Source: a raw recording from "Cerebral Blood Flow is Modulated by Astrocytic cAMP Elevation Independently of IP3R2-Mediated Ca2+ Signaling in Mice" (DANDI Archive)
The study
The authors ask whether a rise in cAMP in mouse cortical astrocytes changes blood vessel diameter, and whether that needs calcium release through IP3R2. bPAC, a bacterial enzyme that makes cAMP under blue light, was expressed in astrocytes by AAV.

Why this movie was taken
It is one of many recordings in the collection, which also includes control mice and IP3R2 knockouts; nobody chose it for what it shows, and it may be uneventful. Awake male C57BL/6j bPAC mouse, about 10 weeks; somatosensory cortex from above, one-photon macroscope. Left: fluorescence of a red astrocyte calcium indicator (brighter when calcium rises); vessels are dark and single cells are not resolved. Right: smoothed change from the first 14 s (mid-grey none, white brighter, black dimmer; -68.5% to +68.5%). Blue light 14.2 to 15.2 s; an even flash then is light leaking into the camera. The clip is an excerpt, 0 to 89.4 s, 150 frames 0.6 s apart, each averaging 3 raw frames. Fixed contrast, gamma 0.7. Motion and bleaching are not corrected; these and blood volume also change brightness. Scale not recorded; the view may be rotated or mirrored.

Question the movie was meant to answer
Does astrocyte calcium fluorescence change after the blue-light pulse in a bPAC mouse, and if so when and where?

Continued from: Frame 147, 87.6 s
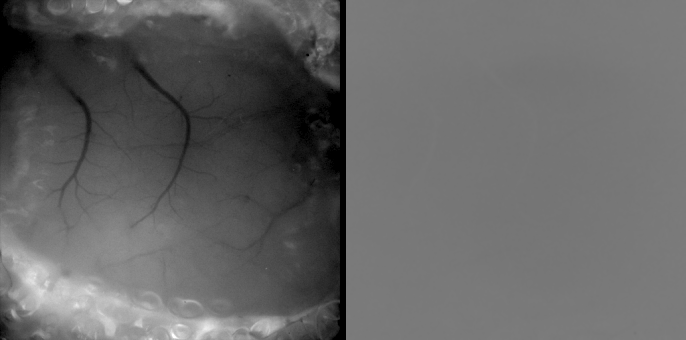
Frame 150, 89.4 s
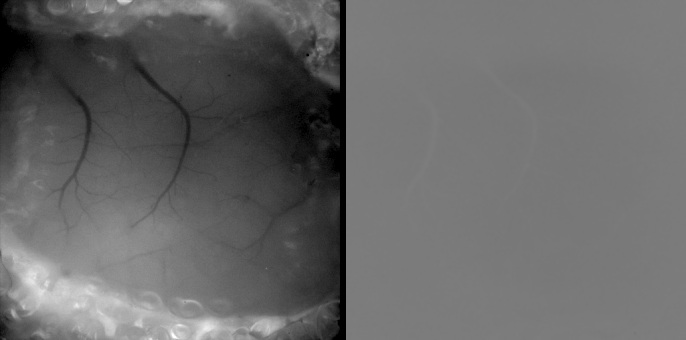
The astrocytes end the recording at rest. Their pooled signal stays a few percent below its pre-pulse average, lowest at 87.6 to 88.2 s and slightly recovered by 88.8 to 89.4 s. The change is nearly even across the cortex and small, so it is not a calcium event.

The trunks' bright outlines are faint at 88.2 s, then strengthen at 88.8 to 89.4 s, when the trunks are about 14% less deep against the tissue than at baseline. The fine vessels lose contrast by a similar amount, so a small focus change or brain movement is the more likely cause; a brief drop in absorbing blood remains possible. The trunks looked much the same in the first frame, so this is not a lasting effect of the light. Neither trunk clearly changes width.

Overall, astrocyte fluorescence rose broadly by more than half within about 2 s of light-off and largely recovered within several seconds. This fits a bPAC-triggered calcium rise, and a control mouse in the same collection brightened by only about 10% after its flash, but one control and no knockout cannot assign it to cAMP or IP3R2, and no diameter response is resolved.

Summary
Cortical astrocytes wrap blood vessels and release stored calcium when their receptors are activated. Here bPAC lets blue light raise cAMP instead, while an indicator reports pooled astrocyte calcium; cAMP itself is not measured. Before the pulse the signal made one small bump, from 5% above to 3% below its average. During the light (14.2 to 15.2 s) a leak flash took it to about 17% above baseline. Once the light was off, fluorescence averaged 36% above baseline at 15.6 s, about 50% in the strongest tissue, and peaked near 16.8 s at 56% or more, past the display ceiling around the lower vessel ends. It then fell across the whole window, roughly halving every 1.2 s, to 12% by 20.4 s and 7% by 22.2 s, and held a plateau near 9%. Smaller rises peaked near 31, 34, 41, 53, 64 and 81 s, and the signal ended a few percent below baseline. No sharp travelling front was seen. The trunks deepened by about a quarter against the tissue at 18.0 s, but their width changed by no more than about 5%, so vascular coupling remains undemonstrated.

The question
Yes: astrocyte calcium fluorescence changes after the pulse, broadly across the exposed cortex and most strongly around the lower ends of the two trunks. The movie answers when and where clearly, except for the exact onset, partly hidden by the flash (14.4 to 15.0 s), and the clipped peak. Frames at 15.6 to 16.8 s show the rise, and 17.4 to 22.2 s most of the recovery. Its continued growth after light-off rules out leaked light. In the same collection, one control mouse brightened by only about 10% after its flash, while other bPAC recordings, including two from this mouse, reached about 20 to 70%. That supports a bPAC-dependent response of very variable size, but the cause is answered only partly: arousal, indicator photophysics, blood absorption and movement are not fully excluded, and more controls and knockouts are needed to test cAMP and IP3R2. The late bumps cannot be tied to the pulse; the control mouse shows rises of 14 to 16% too.

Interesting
1. Calcium falls within seconds, although in neurons a bPAC-driven current takes about 10 s to halve (PMC8522238). Astrocyte release may terminate while cAMP is still raised, through IP3-receptor inactivation or store depletion. The fall is clear, the mechanism a guess. Image a cAMP sensor alongside calcium, and repeat pulses at varied intervals to test for refractoriness.

2. Late rises recur irregularly. They could reflect arousal, cycles of store refilling or blood-volume changes. At 53 and 81 s a slight sideways brain shift accompanies the onset, and tissue around the third, branching vessel peaks a few tenths of a second after tissue around the first trunk. Confidence that they are calcium is moderate at best. Track pupil and locomotion, add a calcium-insensitive reference, and record longer baselines.

3. The response is strongest around the lower trunk ends, the brighter side at rest. Astrocytes there may express more bPAC or receive more light, or may differ regionally in calcium release. The unevenness is clear; a physiological difference is uncertain. Map expression by histology, measure light dose, and compare with noradrenaline-evoked responses.

